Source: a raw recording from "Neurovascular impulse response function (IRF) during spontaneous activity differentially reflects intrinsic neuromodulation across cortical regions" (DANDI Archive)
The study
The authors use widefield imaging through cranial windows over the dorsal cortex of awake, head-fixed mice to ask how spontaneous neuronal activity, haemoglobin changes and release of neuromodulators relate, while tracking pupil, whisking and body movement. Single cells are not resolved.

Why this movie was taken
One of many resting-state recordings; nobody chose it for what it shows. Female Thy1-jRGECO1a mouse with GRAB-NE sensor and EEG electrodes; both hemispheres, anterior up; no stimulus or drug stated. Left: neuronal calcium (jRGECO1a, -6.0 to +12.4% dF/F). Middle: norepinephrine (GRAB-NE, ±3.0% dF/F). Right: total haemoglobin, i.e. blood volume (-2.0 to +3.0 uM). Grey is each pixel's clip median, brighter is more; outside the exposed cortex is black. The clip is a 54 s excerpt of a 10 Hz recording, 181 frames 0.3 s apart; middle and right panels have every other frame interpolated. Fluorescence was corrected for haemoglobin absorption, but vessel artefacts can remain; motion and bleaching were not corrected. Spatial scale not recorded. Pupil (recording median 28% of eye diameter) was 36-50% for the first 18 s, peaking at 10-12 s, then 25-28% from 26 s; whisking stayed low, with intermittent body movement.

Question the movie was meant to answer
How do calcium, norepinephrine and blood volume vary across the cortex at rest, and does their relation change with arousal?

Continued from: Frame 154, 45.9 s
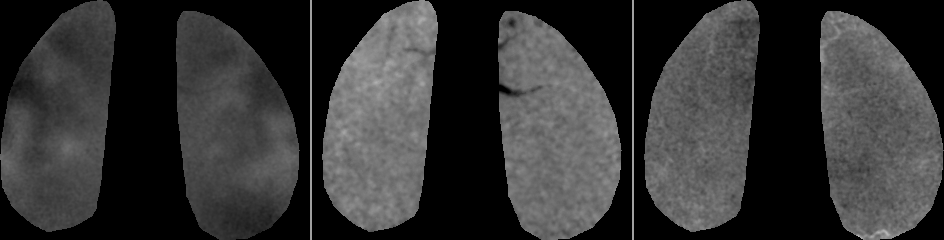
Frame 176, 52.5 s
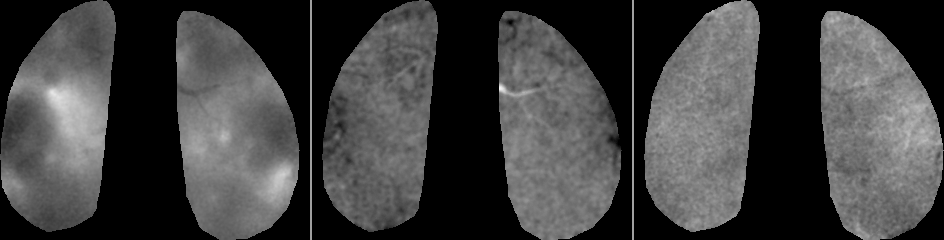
Pyramidal neurons pass through a broad lull, rebuild in lateral cortex, then shift into a strong medial burst. At 46.5 s calcium drops across both hemispheres, deepest in left lateral cortex. At 47.1 s the hemispheres diverge: left lateral, probably somatosensory, cortex fires while right lateral cortex lies far below its median. Haemoglobin below its median there makes absorption an unlikely cause, so a one-sided local down state is plausible. Lateral foci fire on both sides by 48.3 s, right lateral and anterolateral cortex bursts at 48.6 s, and activity turns medial near 49 s. Paired lateral firing returns at 51.3–51.9 s, stronger on the left. By 52.5 s central and medial cortex is active on both sides, about twice as strong in left central cortex, with a right posterolateral focus and quieter lateral territories.

Blood volume rises by 48.0 s, reaches a low near 51.0 s, then refills both hemispheres by 52.5 s, most in right lateral cortex and its branches. That local excess fits dilation about a second after the lateral burst; the even left filling suggests added shared vascular control.

GRAB-NE moves inversely to haemoglobin, mainly on the left. By 52.5 s a right frontal vessel turns bright as its own haemoglobin falls while surrounding sensor signal dims, implicating absorption or motion, so norepinephrine release or constriction remains unproven.

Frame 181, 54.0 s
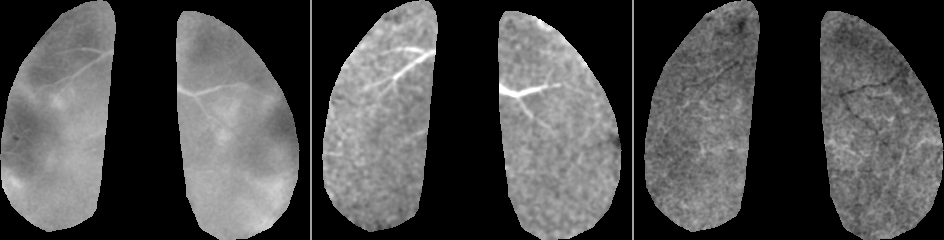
Pyramidal neurons end the medial burst by handing it from left to right. Left central calcium fades by 53.1 s as right central, probably somatomotor, cortex peaks; both sides decline to 2–4% above their medians by 53.7 s. This brief right lag again allows callosal recruitment or staggered shared drive. At 54.0 s calcium rises over nearly the whole cortex except the lateral territories, to 4–5% on average, strongest posterolaterally. Activity may be renewed, but part is probably absorption or motion, because vessels brighten in both fluorescence maps as haemoglobin falls.

Blood volume is highest near 53.4 s, about a second after the medial burst, as delayed dilation predicts, then falls, most at the frontal poles. Fine posteromedial branches and right lateral ones stay haemoglobin-rich, so arterioles supplying recently active cortex may remain dilated while shared vascular tone pulls volume down elsewhere.

GRAB-NE dims at 53.4 s, with a dark left medial patch in the same place as during the 10.5–11.1 s hyperaemia, then brightens across both hemispheres by 54.0 s. Release with constriction would fit, but the pupil is small and midline-draining vessels flip bright–dark–bright, opposite to haemoglobin, so absorption or motion probably dominates. Interpolation prevents ordering the two.

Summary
Pyramidal neurons switch between cortical territories within a few tenths of a second, probably through callosal coupling and shared subcortical drive. Arterioles should respond more slowly, dilating to supply active tissue. Locus coeruleus norepinephrine can constrict them, although removing it both weakens and strengthens functional hyperaemia in other work [PMC10923894].

Posterolateral cortex rose and fell with medial cortex (correlation about 0.9). Lateral cortex was more independent: it traded places with medial cortex at times, for example at 5.1, 15.3, 35.7 and 52.5 s, but not strictly (about +0.3 over the clip). Near the pupil peak, with body movement also high, intense central and medial bursts (9.0–11.4 s) accompanied the strongest hyperaemia. Blood volume filled medial cortex by 10.8 s, outlasted the bursts on the right at 12.0 s, then collapsed by 12.6 s. Later swells were weaker and wider.

After the pupil shrank, neurons still produced strong bursts (left 22.5 and 32.1 s; paired 26.7, 39.0, 39.9 s), separated by deep lulls (30.9, 37.8, 41.1–41.4, 46.5 s). GRAB-NE fluctuated across both hemispheres throughout.

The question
The movie answers this partly. Calcium varies fast and regionally. The hemispheres match closely in medial cortex (correlation about 0.96) and least in lateral cortex (about 0.46), as bilateral symmetry declines away from the midline in other mice [PMC6510533]. Blood volume varies more slowly and widely. Medial blood volume follows medial calcium by about 0.6–0.9 s, including after the 35.4–35.7 s activity, where blood volume was still low during the firing.

GRAB-NE tends to move opposite to haemoglobin on the left (correlation about −0.4) but hardly on the right. A recording from another mouse with a norepinephrine-blind mutant sensor shows a similar inverse relation (−0.3 to −0.4), flipping vessels and steps above 1%, so this pattern is not evidence for constriction. Widefield GRAB-NE signals have resembled those of inert GFP elsewhere [PMC12119086]. The 13.2 s peak, near 2% and larger than any in that control, is the best release candidate, yet remains unproven.

Whether arousal changes the relation is unresolved: there is one pupil episode, it coincides with body movement, and coarse sampling hides short lags.

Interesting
1. Anterolateral and lateral cortex fell into deep lulls, often near strong bursts and sometimes on one side. The largest came with the small pupil, but a deep left lull at 13.8 s came while it was still large, so low arousal may favour rather than cause them. I am fairly sure of the lulls, less of their cause, since the signal is relative to the clip median. EEG or laminar recordings could test for local down states.

2. Lateral bursts were often one-sided, and leadership swapped: right lateral cortex led near 18.9 s, left near 29.4 s, and left central cortex led before 53.1 s. This could reflect mutual callosal recruitment or staggered thalamic drive. The lags are visible but few. Faster imaging with reversible callosal or thalamic silencing could separate these.

3. The pupil-peak bursts drew the largest hyperaemia, but not more per unit of calcium: medial blood volume rose about 0.08–0.10 µM per %·s of calcium, against 0.2–0.4 on the left near 36 and 53 s. Dilation may saturate, norepinephrine may restrain it, or shared swells may inflate the later events; both signals also reach the display ceiling, so my confidence is low. Matching burst size and movement across pupil states, then blocking adrenergic receptors locally, would test this.

